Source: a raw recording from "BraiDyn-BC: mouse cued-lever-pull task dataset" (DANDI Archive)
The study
A shared collection in which 25 water-restricted, head-fixed mice learned over 15 sessions to pull a lever with the right forelimb within 1 s of a tone and hold it for water, during wide-field cortical calcium imaging. It was made to relate cortex-wide activity to movement and to behavioural change during learning.

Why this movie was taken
One recording of many, not chosen for its content; training day 6 of 15 (42 of 57 trials rewarded). Awake female VGluT1-Cre::Ai162 mouse, 161 days old; GCaMP6s in excitatory neurons reports population calcium, not single cells. Dorsal cortex through intact skull: olfactory bulbs top, visual cortex bottom, left hemisphere left. Left panel: blue-excited fluorescence. Right panel: blue minus violet dF/F against each pixel's 25th percentile in this clip, -8.1% (black) to +34.7% (white); some blood-flow signal remains on vessels. 199 frames, about 0.3 s each (9 raw frames averaged), 0-59.4 s; no spatial scale. Tones (0.2 s): 3.9, 31.1, 51.6 s (successful pulls), 46.6 s (missed). Water: 4.4, 31.9, 52.2 s. Longest pulls: 4.2-9.2, 31.7-36.4, 52.1-55.7 s, with licking at about the same times; many brief pulls between, mostly with licks.

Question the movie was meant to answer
Does cortical activity change around tones, pulls, licking and water, and if so where and when?

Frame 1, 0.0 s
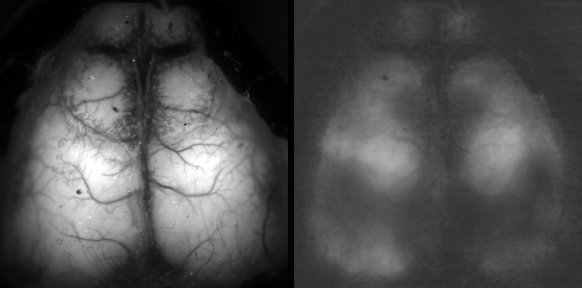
The dorsal cortex is a sheet of connected areas: frontal motor areas plan and drive movement, the somatosensory areas behind and lateral to them receive touch and body-position signals, retrosplenial cortex lies along the posterior midline, and visual cortex sits at the back. Excitatory neurons carry GCaMP6s, so the dF/F signal reports pooled calcium from their spiking and synaptic input, including neuropil. The experiment asks how these areas respond when a tone prompts a right-forelimb pull, and then to water and licking. Limb pathways cross, so forelimb-specific activity should favour the left hemisphere, whereas licking and arousal should engage both.

Almost 4 s before the first tone, the cortex is already active in a patterned way. The strongest calcium signal fills a patch in each hemisphere, probably limb and trunk somatosensory cortex, with a left-sided extension reaching laterally. Anterior frontal cortex is moderately raised, as is posterior visual cortex, more on the left, while medial frontal, retrosplenial and intervening parietal cortex stay near baseline. The near-symmetry argues against a purely right-forelimb signal; posture, spontaneous movement or a preceding brief pull could all contribute. GCaMP6s decays slowly, so some of this calcium may reflect activity from before the clip.

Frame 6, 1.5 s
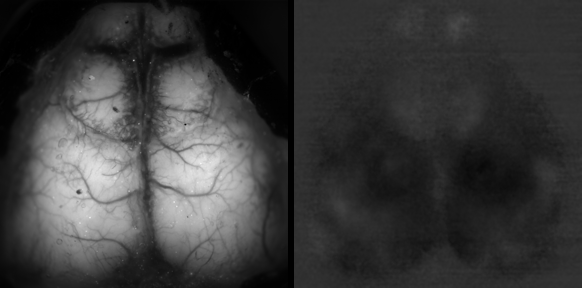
The limb/trunk somatosensory cortex is going quiet: calcium in both patches drains away over about a second, roughly as GCaMP6s would clear once most spiking stopped. Anterior frontal cortex fades early. The left somatosensory patch shrinks to a small core that outlasts the right, and visual cortex weakens more slowly before it too is lost. This supports the earlier suggestion that the clip opened on the tail of a preceding active episode, although the movement behind it, if any, is unknown.

The olfactory bulbs behave differently, brightening to about 0.6–0.9 s while cortex falls, then fading. Mitral and tufted cells there may be following sniffing, and their separate timing argues against a global intensity change.

By 1.5 s, somatosensory cortex, most clearly on the right, lies below its low-activity reference, perhaps through reduced excitation or residual blood-volume signal. Medial frontal cortex, probably secondary motor, now rises faintly on both sides, over 2 s before the tone, so the tone cannot have caused it.

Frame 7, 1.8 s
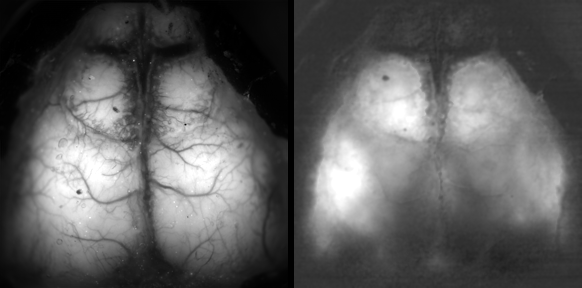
A broad burst of excitation sweeps frontal and lateral cortex within a single 0.3 s step, far faster than the earlier decline, as expected when many neurons fire together and GCaMP6s rises quickly. Both frontal motor regions brighten, most strongly the left posteromedial part, where the faint rise at 1.5 s may have been the leading edge. Lateral somatosensory cortex also activates on both sides, but a left patch, probably whisker barrel cortex, saturates the scale. The limb/trunk areas rise less than the frontal and barrel foci, to about 15–20%, and posterior visual cortex stays low. The olfactory bulbs have lost their glow, so this is not a uniform brightness change.

The tone is still about 2 s away and no lever pull is logged, so neither cue nor pull explains the burst. A single lick contact at 2.0 s falls within this frame and could add a bilateral orofacial component. The paired left frontal and barrel foci could reflect right-sided whisking or whisker contact, since whisker motor cortex is densely innervated by barrel cortex (PMC5196025), but large slow fluctuations also occur in barrel cortex without whisker movement during quiet wakefulness (PMC6331430). One frame cannot show whether frontal or sensory cortex led.

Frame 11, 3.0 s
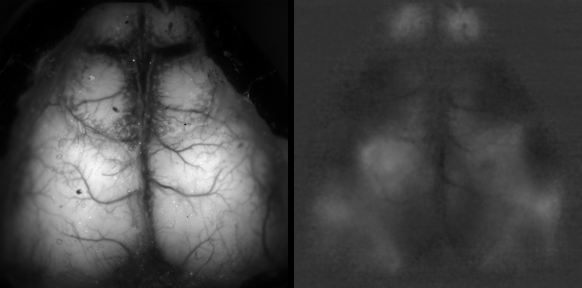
The burst ends quickly and activity contracts to body somatosensory cortex. Frontal and barrel signals fall steeply by 2.1 s and are largely gone by 2.7 s, so this was a brief volley, not sustained drive. The steepest drop is fast for GCaMP6s, so blood volume may exaggerate it; the midline flash at 2.1 s follows vessels and comes with the lick contact at 2.0 s, so it is probably a movement-linked vascular signal.

The limb/trunk areas keep their calcium as their surroundings fade, and a focal left core stands out at 2.4–2.7 s. This later emphasis could be sensory feedback from a limb or postural movement, although no lever pull is logged. The right patch fades more by 3.0 s, when weaker paired foci also appear farther back and to the side, at the posterior edge of somatosensory cortex.

Frontal and anterolateral cortex then dip below reference, probably through reduced firing or activity-driven blood inflow absorbing light. The olfactory bulbs brighten again as cortex quiets, repeating their earlier offset and keeping sniffing plausible. The tone has still not sounded.

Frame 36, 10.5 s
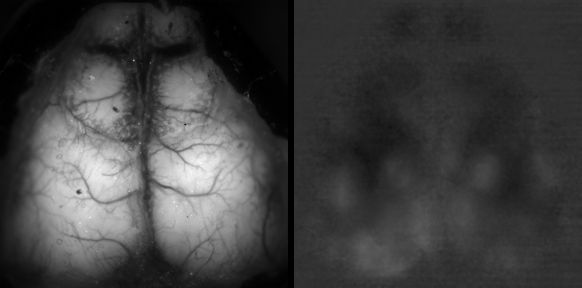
The rewarded pull recruits cortex in two stages: a broad, brief activation, then sustained activity in limb somatosensory cortex. A deep trough comes first: frontal, limb and anterolateral cortex sink from about 3.3 s, and limb and anterolateral cortex are already far below reference at 3.6–3.9 s. The trough therefore begins before the 3.9 s tone, and probably reflects reduced firing and blood inflow after the burst. At 4.2 s, when the pull and licking start, cortex is already climbing back. Lateral frontal, anterolateral and limb cortex rise on both sides at 4.5 s, about when water arrives, and the broad activation peaks at 4.8–5.1 s, fitting pulling, licking and reward arousal together. The bright midline follows vessels and is probably blood-flow residue.

Frontal signal largely fades by 5.7 s, while limb cortex persists and strengthens again at 6.6–7.2 s without a new tone or water drop. Through the hold the left limb patch averages about 11% and the right about 6%. Such persistence suggests ongoing limb feedback; the right patch probably adds postural bracing or left-limb movement. Visual cortex dips meanwhile, most clearly around 6.3 s.

The limb signal drops within about a second of release at 9.2 s and leaves only weak foci by 10.5 s, while retrosplenial and left visual cortex rise slightly, so activity shifts backward as movement-related drive ends.

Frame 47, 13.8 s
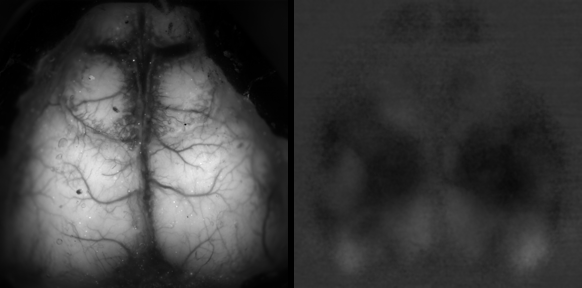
After release, activity passes from a medial-posterior network to a broad activation around a brief pull, with no tone. From about 10.2 s retrosplenial and left visual cortex rise, and by 11.1 s medial frontal cortex and small lateral foci, perhaps barrel cortex, join them while limb cortex falls below reference. This begins about a second before the lever moves, so the pull cannot have started it. During the 11.4–11.9 s pull with licking, excitation spreads across both hemispheres and is strongest in lateral and visual cortex at 11.4–12.0 s; limb cortex rises modestly to about 6–7% on both sides. Movement therefore probably adds to an activity pattern already under way, perhaps with arousal. The midline flash at 11.7 s follows vessels and coincides with the movement.

Limb and barrel signals outlast the frontal one at 12.6 s, more on the right, so this is not specific to the right forelimb. Nearly all cortex then drops below reference at 13.2 s, probably through reduced firing plus blood inflow. The olfactory bulbs again brighten as cortex falls.

By 13.8 s retrosplenial cortex and paired posterolateral visual foci recover, but limb cortex stays low. The joint medial frontal, retrosplenial and posterior rise resembles the default-mode-like network described in awake rats (PMC3220684), though resemblance alone does not establish the same network.

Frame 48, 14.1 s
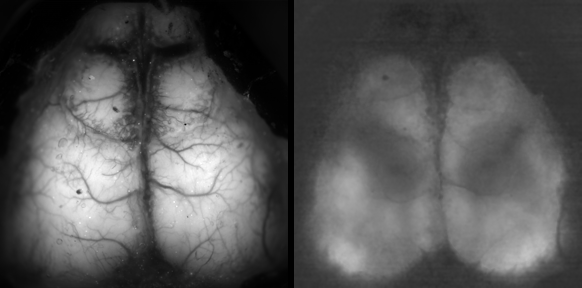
A new wave of excitation engages most of the dorsal cortex within one 0.3 s step, but it at first largely spares limb and trunk somatosensory cortex. Calcium climbs most in the posterolateral visual areas, where the paired foci at 13.8 s now look like the leading edge, and in a left lateral patch, probably barrel cortex. Retrosplenial and frontal motor areas rise more moderately on both sides. The limb areas recover from below reference to only about 5%, leaving a dark island in each hemisphere.

The last tone was 10 s ago and the next is 17 s away, so this is not cue-driven. A brief pull is logged from 14.3 s and a lick from 14.4 s, so the wave begins with or just before movement; it could include movement preparation or arousal as well as movement itself. Weak limb recruitment argues against limb feedback as the source of this first rise. Residual inhibition or blood volume after the preceding limb activity could also mask a rise there. The midline vessels stay dark while the tissue beside them brightens, and the olfactory bulbs stay low, which favours a neuronal origin over a uniform intensity change.

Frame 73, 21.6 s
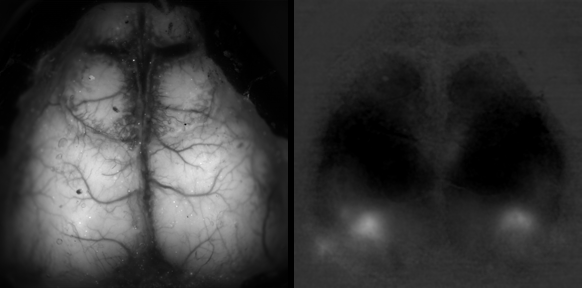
The cortex runs through a series of activations around brief uncued pulls, then sensorimotor areas fall silent or nearly so while visual cortex takes over. The previous wave peaks at 14.4 s, now raising limb cortex as well (about 14%), and has collapsed by 15.3 s. At 15.9 s a momentary pull without a logged lick accompanies a strong paired rise in posteromedial frontal cortex, while limb cortex stays below reference. The same frontal regions, with left barrel cortex (probable), rise again from 16.8 s and peak at 17.4 s, as a pull with licking begins; limb cortex is still low. Brief pulls therefore do not always raise limb cortex. Around the 18.7 s pull the limb rise is modest and mainly right-sided.

Left barrel cortex begins to rise at 19.2–19.8 s, and by 20.1–20.4 s frontal and lateral cortex fire in a near-global burst that coincides with another pull and lick; this time limb cortex joins in (about 20%) while two posterior visual patches stay low. Because the barrel rise leads the pull, the burst is not simply feedback from it.

By 21.6 s the pattern has reversed: limb and lateral somatosensory cortex reach the bottom of the display range, and paired visual foci are active. Reduced firing probably combines with blood inflow. The olfactory bulbs glow through much of 15–19 s, even during frontal activity, so their opposition to cortex is not a fixed rule.

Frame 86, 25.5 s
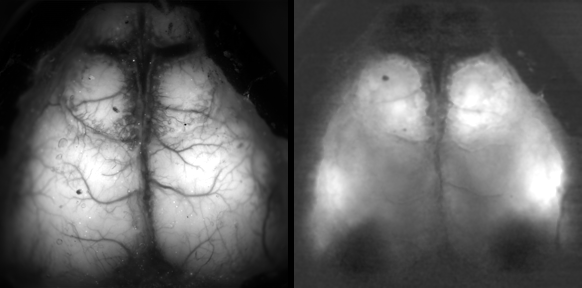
The frontal motor and lateral somatosensory areas recover from the silent phase, build a weak paired activation, then fire in a large burst. At 21.9–22.2 s small paired anterolateral frontal foci join the visual ones while limb cortex is still silent. A pull with licking at 22.5–23.0 s is followed by a modest limb rebound on both sides, peaking at about 9% near 23.1–23.4 s, while visual activity weakens. By 24.3 s limb cortex has dipped again and calcium gathers in two posteromedial frontal foci, probably secondary motor cortex, and in both lateral patches, probably barrel cortex. The frontal foci strengthen by 24.9 s, before both regions jump at 25.2–25.5 s. Limb cortex rises less, and posterior visual cortex stays near or below reference.

The build-up lasts about a second, and frontal and lateral foci appear together, so neither clearly leads. No pull or lick is logged between 23.0 and 26.7 s, and body movement is about half the session average, so the burst is not explained by the lever task. Whisking remains possible but unmeasured; a large bilateral fluctuation of a quiet cortex would also fit, as in mice holding still (PMC6510533). The right side is now slightly stronger, so this network is not tied to right-sided movement. Midline vessels stay dark beside bright tissue, supporting neuronal calcium. The visual drop could be active suppression, reduced input or blood inflow.

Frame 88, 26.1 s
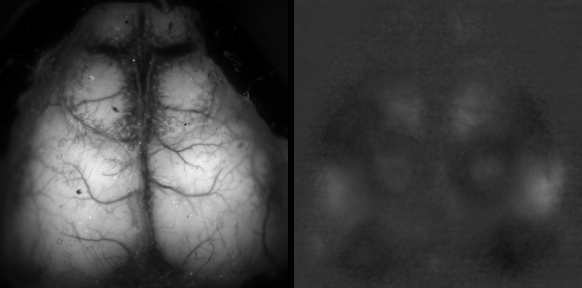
The burst ends almost as abruptly as it began, and the cortex contracts to the sites where it started. Within 0.6 s the broad frontal and lateral calcium signal collapses, frontal cortex falling from about 31% to 4%. It leaves weak paired foci in posteromedial frontal cortex, probably secondary motor, and stronger ones in probable barrel cortex, still larger on the right. These regions were active before the peak, so they may hold more accumulated calcium or still receive some drive, whereas the areas recruited later simply drop out. Anterolateral cortex between them falls below reference.

Small limb somatosensory cores stand out at 25.8 s and are ringed by below-reference tissue at 26.1 s, but they emerge because their surroundings fall faster, not through a new rise. Visual cortex does not yet take over: both sides sink slightly further, the right more than the left.

So steep a fall is fast for GCaMP6s decay alone, and blood inflow probably deepens it. As after the 1.8 s burst, this looks like a brief volley, with no tone, pull or lick involved.

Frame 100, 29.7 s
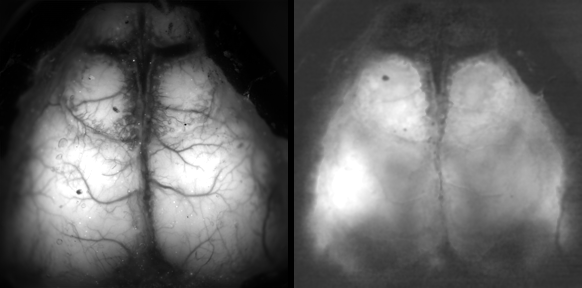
The sensorimotor cortex passes through two quiet phases and then fires in one of the broadest bursts so far. The fall after the last volley deepens at 26.4–26.7 s, when frontal and limb cortex lie far below reference, probably through reduced firing plus blood inflow. A pull with licking at 26.7–27.3 s ends this first quiet phase: the midline vessels glow at 27.0 s, and limb somatosensory cortex rises with the visual areas. The limb signal peaks near 27.9 s, after the pull, and is stronger on the right, so right-forelimb feedback alone cannot explain it. The olfactory bulbs brighten too. By 28.8 s nearly all cortex is low again.

Between 29.1 and 29.7 s calcium surges across both hemispheres, strongest in left barrel cortex (probable) and left posteromedial frontal cortex. Limb cortex rises less, though still to nearly 20%, and posterior visual cortex stays low, repeating the 1.8 s pattern. No pull or lick is logged from 27.3 s until after the tone, and body movement is below the session average, so task movement does not explain the burst; whisking or a spontaneous bilateral fluctuation remain possible. The tone is still 1.4 s away, so it cannot be the trigger; anticipation is possible, but similar bursts occurred far from any tone.

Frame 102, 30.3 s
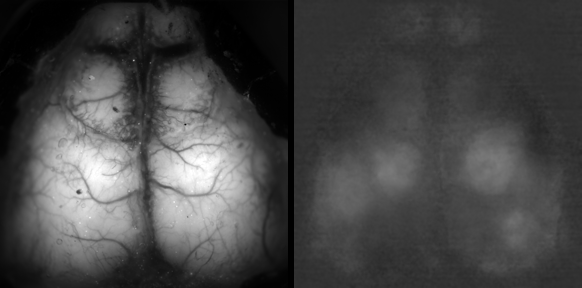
The burst collapses within 0.6 s, and activity retreats from frontal and barrel cortex to limb somatosensory cortex. At 30.0 s calcium has already dropped sharply, with probable left barrel cortex still strongest. By 30.3 s frontal cortex is close to reference and anterolateral cortex at about reference, while the limb patches stand out on both sides. They do so by fading more slowly: limb cortex falls from nearly 20% to 11% over the two steps, while frontal cortex falls from nearly 30% to about 4%. The slower decline could reflect some continuing limb drive or simply calcium clearance, with frontal and anterolateral cortex pulled down further by blood inflow. No lever pull is logged, and the right patch is as strong as the left, so right-forelimb input is not a likely source.

A small right posterolateral focus, probably a visual area, gains signal as everything around it falls, so it does receive fresh excitation. The olfactory bulbs brighten faintly as cortex quiets. The tone is still 0.8 s away.

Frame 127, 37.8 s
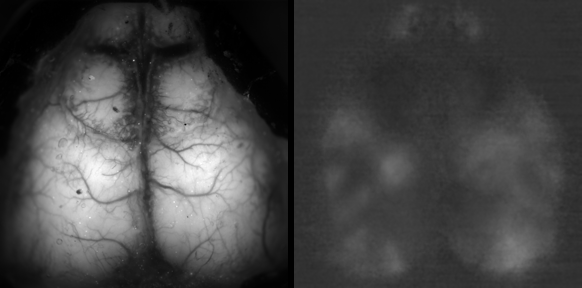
The second rewarded pull largely repeats the first: a quiet sensorimotor cortex, a broad activation, then sustained limb activity. Frontal and anterolateral cortex drop below reference at 30.6 s, and anterolateral cortex is far down by 30.9 s, as posterolateral visual foci brighten, most on the right. This exchange begins before the 31.1 s tone, so the trough cannot be a cue-evoked pause; firing that stays low after the 29.7 s burst, with blood inflow, could suffice. It is still deep at 31.2–31.5 s.

As the pull begins at 31.7 s, limb, lateral frontal and anterolateral cortex rise on both sides, visible at 31.8 s about when water arrives and peaking near 32.4 s, while medial frontal cortex rises less. This fits forelimb and orofacial drive better than the pattern of the earlier spontaneous bursts. From 33 s the limb signal narrows to a stronger left core, about 14% against 7% on the right through the hold, consistent with right-limb feedback.

Just after release, at 36.6–36.9 s, activity spreads around the lateral somatosensory areas, the left limb core briefly strengthens and the olfactory bulbs brighten, perhaps with the movement of letting go. By 37.8 s frontal cortex is low, a left limb core lingers, and posterior visual cortex rises, more on the right.

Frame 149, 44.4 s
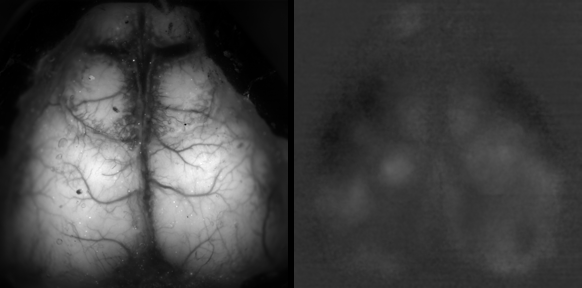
The pattern seen during rewarded pulls returns without a tone or water, then gives way to a different network. At 38.7–39.0 s limb, anterolateral and lateral cortex activate on both sides with moderate frontal activity, much as at 32.7 s. A pull with licking is logged at 38.5–38.9 s, so movement without cue or reward is enough to accompany this pattern. The limb patches remain active at 39.9 s, equally on both sides. The midline glow follows vessels.

By 41.1 s limb cortex is quiet, while left barrel and paired posteromedial frontal cortex (both probable) stand out, more on the left. No pull or lick is logged and body movement is half the session average, so whisking or a spontaneous fluctuation is more likely than task movement. Limb cortex then dips a few percent below reference at 42.0–42.3 s as right visual cortex spreads. That visual area stays the brightest through a broad sensorimotor rise that accompanies another pull with licking at 42.5–42.9 s; left-field input or local spontaneous activity is possible.

By 44.4 s this rise has collapsed: anterolateral cortex is below reference, and a small left limb core persists. The olfactory bulbs glow with limb activity at 39.9 s and darken with limb cortex at 42.3 s, further weakening the idea that they oppose cortex.

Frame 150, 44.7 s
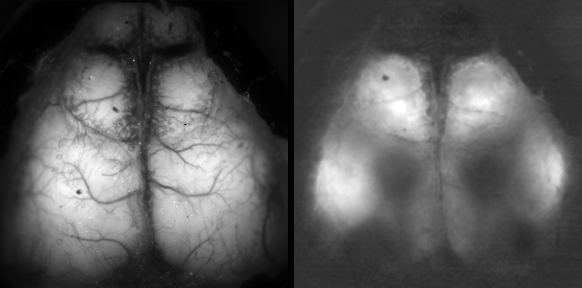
The frontal motor and lateral somatosensory areas fire together in one of the strongest bursts so far, within a single 0.3 s step and almost without a visible build-up. Calcium rises across frontal cortex on both sides and saturates the scale in left posteromedial frontal cortex, probably secondary motor. Probable barrel cortex joins in each hemisphere, more extensively on the left, where a weak focus was present at 44.4 s. Anterolateral cortex climbs from below reference, and retrosplenial cortex rises modestly.

Limb cortex is left out: the patches stay near 4–7% on both sides and become dark islands as their surroundings brighten, so limb feedback is an unlikely driver. The right visual patch and the olfactory bulb glow fade. This repeats the paired frontal and barrel pattern of the 1.8 s and 29.7 s bursts, though with even less limb involvement. No pull or lick is logged between 42.9 and 47.0 s, so task movement does not explain it; whisking or a spontaneous bilateral fluctuation could. The tone is still 1.9 s away, so it is not the trigger. Midline vessels stay dark beside bright tissue, which supports neuronal calcium.

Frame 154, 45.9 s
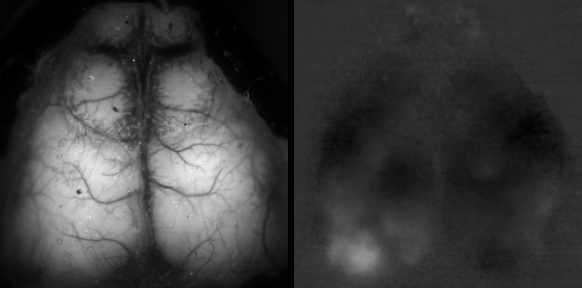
The burst winds down over about a second, a little more gradually than the last two, and activity passes to left visual cortex rather than to limb cortex. Frontal and lateral areas remain strong at 45.0 s and then fall steeply. As after the 25.5 s burst, the last foci to fade are posteromedial frontal cortex, probably secondary motor, and probable barrel cortex, which suggests that drive persists longest there. Anterolateral cortex drops well below reference from 45.6 s, probably through reduced firing plus blood inflow.

Limb cortex gains no clear activation, unlike after the 1.8 s and 29.7 s bursts, so limb feedback is not an obligatory sequel. A left posterolateral visual focus instead appears at 45.6 s and strengthens by 45.9 s, while its right counterpart, dominant near 43 s, stays low. The olfactory bulbs brighten briefly as cortex falls.

The missed tone comes 0.7 s later, but sensorimotor cortex was also low around the successful tones, so this trough alone does not explain the miss.

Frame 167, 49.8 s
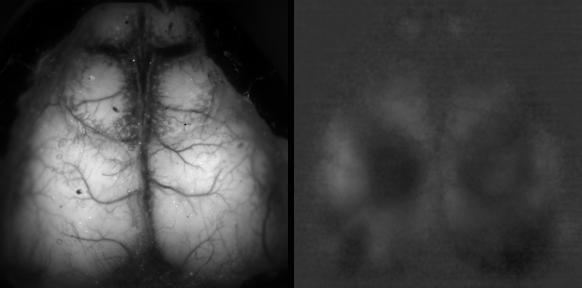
The missed trial still produces the broad sensorimotor pattern seen during rewarded pulls, but it is short-lived. Around the 46.6 s tone, visual cortex is strongly active on both sides, reaching nearly 30% on the left, while frontal, limb and lateral cortex lie below reference. The left visual rise and the sensorimotor trough both began earlier, so the tone started neither. Licking begins at 47.0 s, and by 47.1–47.4 s sensorimotor cortex is rising broadly while the visual foci persist; the midline glow follows vessels and accompanies the movement.

The lever pull comes at 47.6–48.1 s, about 1.0 s after the tone, just too late for water. At 48.0 s limb, lateral frontal and anterolateral cortex are active on both sides, and the limb signal, about 20%, is at least as strong as in rewarded pulls. The miss therefore reflects late or slow action rather than absent sensorimotor activity, and the pattern does not by itself mark success. Without a held pull it largely fades by 49.2 s, and the limb signal lasts longer on the right, unlike the sustained left emphasis during rewarded holds.

By 49.8 s left limb cortex is slightly below reference, and posteromedial frontal and probable left barrel cortex rise weakly, resembling earlier burst build-ups.

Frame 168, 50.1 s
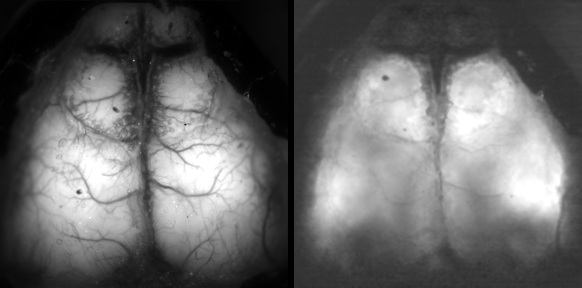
The frontal motor and lateral somatosensory areas turn their weak paired activity into another near-global burst within one 0.3 s step. Calcium saturates the scale in right barrel cortex (probable) and right posteromedial frontal cortex, with strong but smaller peaks on the left. At 49.8 s the left foci were the stronger ones, so the early foci suggest which network will fire but not which hemisphere will dominate. No pull or lick is logged between 48.1 and 52.1 s, so lever movement and licking do not explain it; bilateral whisking or a spontaneous fluctuation remain possible.

Limb cortex rises clearly, the left from below reference, yet stays dimmer than the frontal and barrel peaks; retrosplenial cortex also rises, while posterior visual cortex stays low. The midline vessels remain darker than the tissue, favouring a neuronal signal.

The tone is 1.5 s away, so it is not the trigger. All four tones of this clip follow such a burst by about 1.4–2.1 s, which keeps anticipation possible, but bursts are frequent enough, including far from tones, for coincidence.

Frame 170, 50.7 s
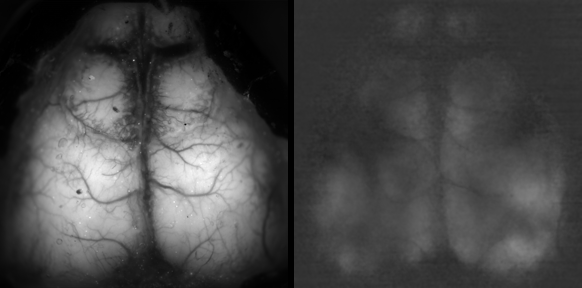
The burst collapses within 0.6 s, and activity passes to visual cortex, mainly on the right. A right posterolateral visual area brightens by 50.4 s while frontal and lateral cortex are already dropping, so it receives fresh excitation rather than merely decaying more slowly. It dims slightly by 50.7 s as a smaller left counterpart becomes distinct. Self-motion signals or local rebound excitation could drive this, but no pull or lick is logged. The visual focus again favours the hemisphere that dominated the burst, as after the 25.5 s and 44.7 s bursts, but the 29.7 s burst broke that rule.

Posteromedial frontal and barrel cortex (both probable) again fade last, with barrel cortex still stronger on the right, while right anterolateral cortex falls slightly below reference. Retrosplenial cortex keeps a weak signal, and limb cortex shows no new activation, so limb feedback is not evident. So fast a fall probably includes blood inflow. The olfactory bulbs brighten slightly as cortex quiets. The tone is still 0.9 s away.

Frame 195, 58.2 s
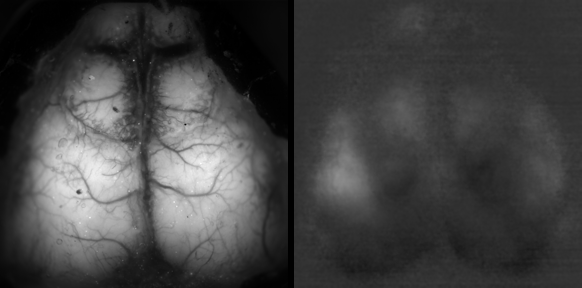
The third rewarded pull runs the same sequence as the first two: sensorimotor silence, broad activation, then sustained limb activity. Frontal, limb and anterolateral cortex sink from 51.0 s, and limb and anterolateral cortex reach the bottom of the display range by 51.3 s, before the 51.6 s tone, so the trough is not a tone response; it follows the 50.1 s burst, probably through reduced firing and blood inflow. It lasts to 51.9 s while weak visual foci persist.

The pull, licking and water come together at 52.1–52.2 s, and limb, lateral frontal and anterolateral cortex rise on both sides within 0.3 s and peak at 52.8–53.1 s around lower medial frontal cortex, fitting forelimb drive plus licking; the midline glow is vascular. From 53.7 s the limb signal narrows to paired cores, about 14% on the left and 6% on the right through the hold, as right-limb feedback predicts and unlike the missed trial. After release at 55.7 s the left core fades to 9% at 56.4 s but rises again to 13% at 56.7–57.0 s as right-sided activity spreads laterally. That renewed rise is not slow calcium clearance; with body movement above average, further limb movement is likely.

By 58.2 s limb cortex is near reference, and left barrel and posteromedial frontal cortex (both probable) rise, resembling the earlier burst build-ups, with no pull or lick logged.

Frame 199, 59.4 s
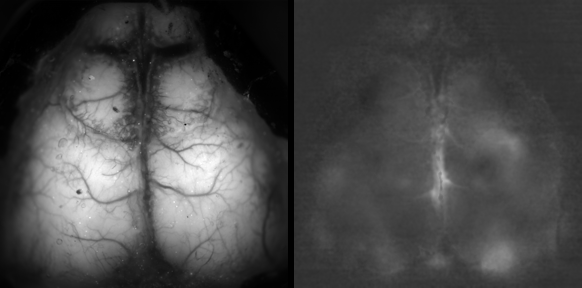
The frontal and barrel network (both probable) reaches only a modest peak this time, about 10%, so the build-up at 58.2 s did not lead to a near-global burst; such paired activity can fade without igniting one. Right barrel cortex nearly catches up with the left by 58.5 s as both posteromedial frontal foci strengthen, while limb cortex stays at or slightly below reference. No pull or lick is logged, so bilateral whisking or spontaneous activity is possible. The network then fades over about 0.6 s.

Right visual cortex brightens by 58.8 s and persists, although the left side led the build-up, so visual activity does not reliably follow the leading hemisphere. Anterolateral cortex dips at 59.1 s, probably through reduced firing plus blood inflow.

At 59.4 s a pull and a lick are logged, and sensorimotor cortex recovers with an arc of new activity around the right limb core. Its right-sided position fits left-limb or orofacial input accompanying the right pull; the midline glow is vascular and again comes with movement. Across the clip, sustained left-biased limb activity tracks held pulls most consistently, while no response specific to the tone or water could be isolated.

